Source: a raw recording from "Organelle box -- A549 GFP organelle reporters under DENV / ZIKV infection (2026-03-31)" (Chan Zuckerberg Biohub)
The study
Live A549 human lung adenocarcinoma cells, each well carrying one GFP-tagged organelle marker, were imaged in 3D every 6 h on a spinning-disk confocal in two uninfected wells, one Dengue-virus well and one Zika-virus well. With this marker there are 17 uninfected, 9 Dengue and 9 Zika fields.

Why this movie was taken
It is one uninfected control field (well A3), for comparison with the infected wells. It was not chosen for what it shows and may be uneventful. Left panel: GFP-tagged EEA1, a marker for early endosomes, as a maximum projection that may not span the cells' whole depth, at gamma 0.7 and fixed contrast; the brightest parts can saturate. Right panel: label-free phase of the same field, one plane. Scale 0.352 µm per pixel. Only 4 frames, at 0, 6, 12 and 18 h after the first frame; cells can move, divide or detach unseen between frames. No correction for bleaching, drift or focus was added. Nuclei and membranes have no separate channel here. Fields of one well may overlap and are not independent replicates.

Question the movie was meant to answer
Without virus, do the EEA1 signal and the cells' number, shape and position change over 18 h, and if so how?

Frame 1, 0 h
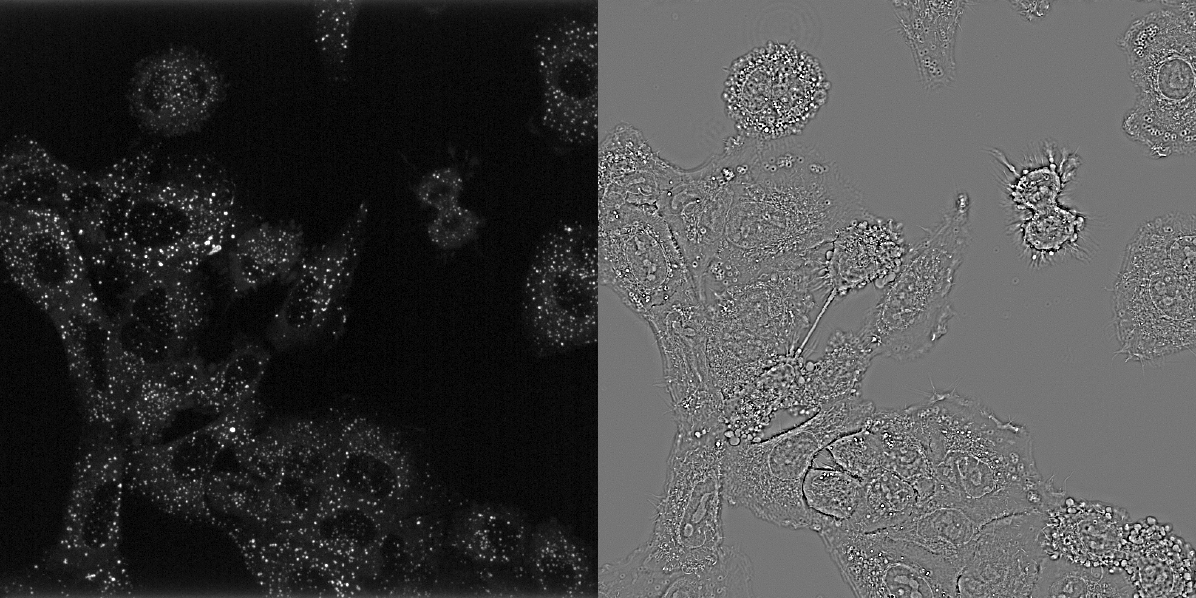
These A549 lung epithelial cells continuously internalise membrane, receptors and fluid, and EEA1 marks the early endosomes where that cargo is first sorted. From other work, EEA1 is a long coiled-coil tether that binds Rab5 and the lipid PI3P on endosomes and helps them fuse (PMC12162657); cargo then recycles or moves on toward lysosomes. Dengue and Zika viruses enter by endocytosis (PMC2592694, PMC7069030), so this uninfected field shows how much the compartment and the cells change on their own over 18 h.

At the start the endosomal system looks well dispersed: most cells hold many separate EEA1 puncta over a faint cytosolic haze, probably unbound protein. Nuclei exclude the haze and appear as dark ovals; the few puncta over them probably lie above or below, merged by the projection. One cell in the upper part of the island has larger, brighter endosomes and a rod-like aggregate or cluster, so the population is not uniform.

The cells form a loose, spread island beside open substrate, covering about 60% of the field. Several rounded cells are crowded with refractile granules and bleb-like spheres, perhaps stressed or loosely attached, though they keep EEA1 puncta. The round body lying apart above the island is probably two closely pressed cells, because a seam runs between two nuclear outlines and the EEA1 haze has two hollows. Beyond the island, two small, joined, rounded cells bristling with retraction fibres are probably daughters finishing cytokinesis.

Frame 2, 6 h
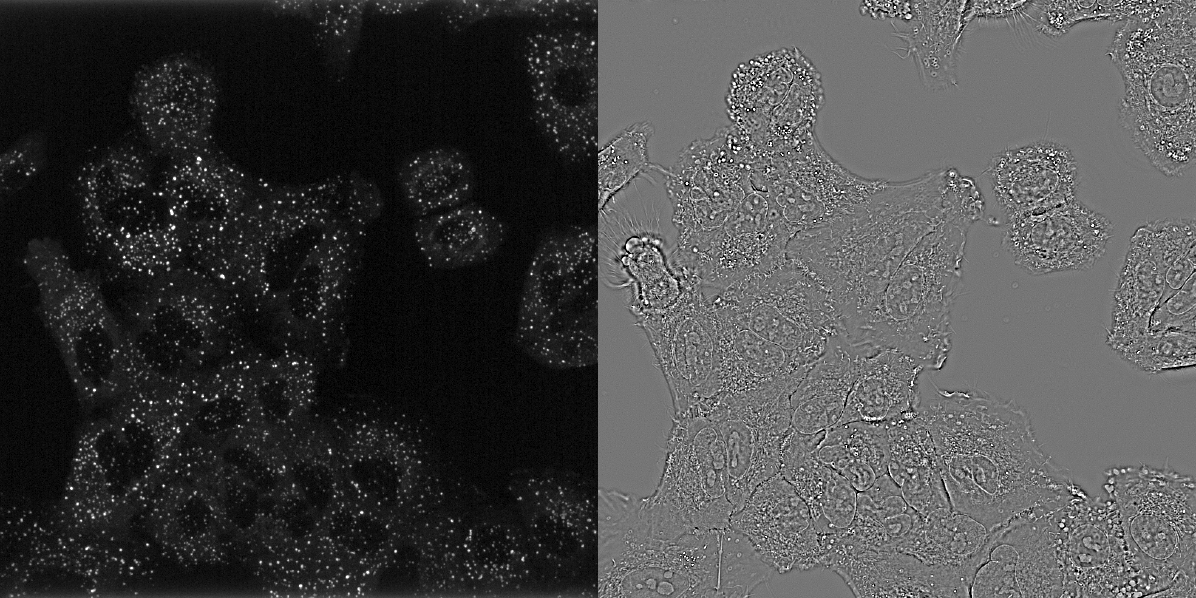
The cells have spread and closed up over more substrate, from about 60% to 70% of the field, while their early endosomes remain numerous, separate EEA1 puncta at nearly unchanged density. The joined pair beyond the island has flattened into two larger, still adjacent cells, which strengthens the reading of daughters re-spreading after division. Their spread area about doubles and their visible puncta rise from about 40 to 95, so flattening accounts for much of the gain. Gaps inside the island have filled, probably through actin-driven protrusion and new cell–cell contacts, and the round granular doublet above now touches its edge, with the seam between its two nuclei clearer. The granule-packed cells inside the island and the bleb-covered cells at its end now have mostly flat counterparts with smooth nuclei, so they were more likely transiently rounded than lastingly damaged, though loss between frames is possible.

Closure is not uniform: at the island's left margin, neighbours have drawn apart and opened bare substrate. There, a refractile, waisted cell with terminal blebs and retraction fibres is probably dividing; it holds cytosolic haze and scattered EEA1 puncta, with no clear nuclear hole in the haze.

An upper cell gathers endosomes beside its nucleus, consistent with dynein-driven transport toward the microtubule-organising centre. The rod-like structure is gone: dispersed, moved or out of range. Virus-free cells thus rearrange substantially within 6 h without obvious endosomal collapse.

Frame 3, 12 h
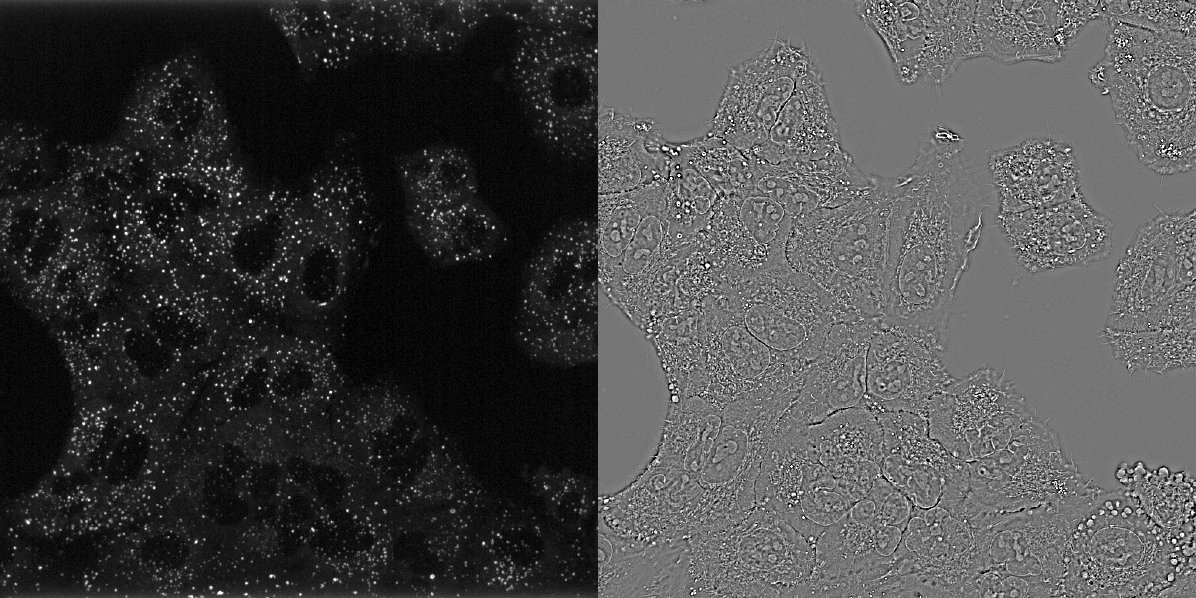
The cells keep knitting into a more continuous sheet, now over about 75% of the field, while their early endosomes stay numerous, separate EEA1 puncta. The gap that lay open at the left margin at 6 h has closed and its refractile cell is gone; two adjacent flat cells with paired nuclei now lie nearby. They may be its daughters, which would support the division reading, but incoming neighbours could also explain them. The margin below is a smooth concave arc, much as at 0 h, perhaps held taut by actomyosin. The round granular doublet above has flattened into the sheet: two nuclei now lie side by side across a dark cell border, each an EEA1-poor oval, so these are probably two sister cells.

On the opposite margin, a cell whose front was broad at 6 h tapers to a thin process, and its side edge looks partly withdrawn, so spreading and retraction coexist. The perinuclear endosome cluster in the upper cells looks looser, suggesting a reversible arrangement. A short EEA1 rod beside another nucleus could be an elongated endosome or several aligned ones.

At the island's lower end, cells again carry large refractile spheres, as cells there did at 0 h before most flattened by 6 h. The spheres contain faint EEA1 haze but no bright rims, which fits cytoplasm-filled blebs better than vacuoles. One of these cells has a smooth, intact nucleus and all keep puncta, so blebbing without virus can recur and need not mean death.

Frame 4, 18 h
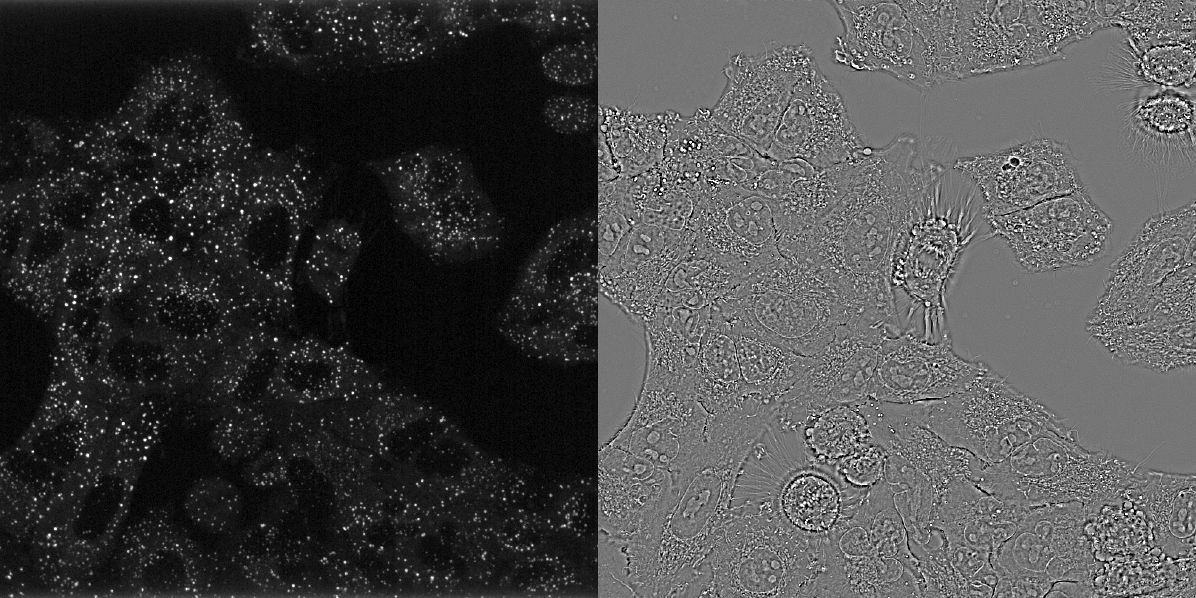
Several cells have left their spread shape to divide or contract while early endosomes elsewhere stay numerous and separate, so local rounding now accompanies continued closure of the sheet, which covers about 80% of the field. The island-edge cell that was tapering at 12 h has rounded, leaving long retraction fibres at both ends, and is probably in anaphase. Two facing, fringed arcs lie about 9.5 µm apart inside it, and each coincides with a dark band in the EEA1 haze, as separating chromosome masses would. Its endosomes persist as discrete puncta, grouped near one pole and scattered between the bands; its EEA1 rod is no longer visible.

At the upper right, two small rounded cells with retraction fibres sit where one broad cell lay. They are probably daughters late in division, and both have kept plentiful EEA1 puncta. Inside the sheet, a spherical cell about 20 µm across has even cytosolic haze with no nuclear hole, consistent with mitotic nuclear envelope breakdown, although its height could hide the nucleus. It too keeps separate puncta. Beside it a gap has opened to bare substrate, with EEA1 signal at background, and retraction fibres cross it, so rounding tears local openings in the sheet. The adjacent bumpy cells could be dividing or dying.

The blebbing cells at the island's lower end are compact and granular, perhaps the same cells as before. They still hold separate EEA1 puncta, so stress or contraction is as likely as death.

Over 18 h, uninfected cells thus reshape and probably divide, without obvious sheet-wide loss or clustering of EEA1 endosomes.

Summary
These A549 cells sort internalised cargo in early endosomes, where EEA1, as known from other work, tethers vesicles by binding Rab5 and PI3P (PMC12162657). At 0 h the cells formed a loose island with scattered EEA1 puncta, several granular or blebbing rounded cells, a round doublet above, and a joined rounded pair outside it. By 6 h the pair had flattened into two adjacent cells, probably daughters, and the island had closed many gaps while opening one at its left margin. A refractile, waisted cell there was probably dividing. By 12 h that gap had closed, flat neighbours occupied the area, and the doublet had flattened into two bordered cells. An edge cell was tapering, and cells at the island's lower end were blebbing again. By 18 h the edge cell had rounded and was probably in anaphase, two small rounded cells replaced one broad cell at the upper right, and a spherical cell inside the sheet was probably mitotic beside a newly bared gap. Throughout, most flat cells kept dispersed endosomes, despite brief local clusters and rods.

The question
The movie answers this largely for one field. Cell shape and position clearly change: the cells cover about 59, 70, 76 and 80% of the field at 0, 6, 12 and 18 h, while single cells round, bleb and re-spread. Number probably rises too: by eye there are about 30 nuclei or rounded cells at 0 h and a little over 50 at 18 h, some nuclei being lobed or overlapping. Division contributes, but cells also enter across the field edges, so births cannot be counted. EEA1 changes little per cell area: puncta density is 6.5, 6.6, 6.8 and 6.8 per 100 µm², and median brightness over cells is steady, so the larger total mainly follows the larger cell area. Three other uninfected fields, two from another well, also gained cover (by 16 to 25 percentage points) and changed in puncta density by about 10% or less between 0 and 18 h. Projection depth, saturation and undetected bleaching offset by new protein still limit this, and fields of one well are not independent.

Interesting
1. Early endosomes stay as discrete EEA1 puncta through apparent division: in the anaphase-like cell, the spherical cell and the late-division pair at 18 h. In the joined pair at 0 h they are dimmer and fewer per cell, but their density is about the field average and the count rises as the cells flatten by 6 h, so height may explain the difference. In other human cells, Rab5 endosomes on the spindle carry less EEA1 than those in the mitotic cytoplasm (PMC6163544). Moderate confidence that puncta persist, low for any change in recruitment; full-depth imaging every few minutes with DNA and microtubule markers would test this.

2. Rod-like EEA1 structures stand out at 0 h and beside another nucleus at 12 h, without persisting visibly; shorter elongated objects occur in every frame and in other uninfected fields. They could be endosomal tubules, aligned or touching endosomes, or tagged-protein aggregates. Moderate confidence in their appearance, low in identity; Rab5 and PI3P co-labelling, endogenous EEA1 staining and electron microscopy would distinguish these.

3. Granular or blebbing cells without virus can recover: the upper doublet flattens by 12 h, and cells at the island's lower end are blebbed at 0 h, mostly flat at 6 h, blebbed at 12 h and compact at 18 h while keeping EEA1 puncta. Blebbing alone is therefore a poor sign of infection or death. Moderate confidence, because identity is not tracked across 6 h; continuous tracking with caspase and membrane-integrity dyes would test it.

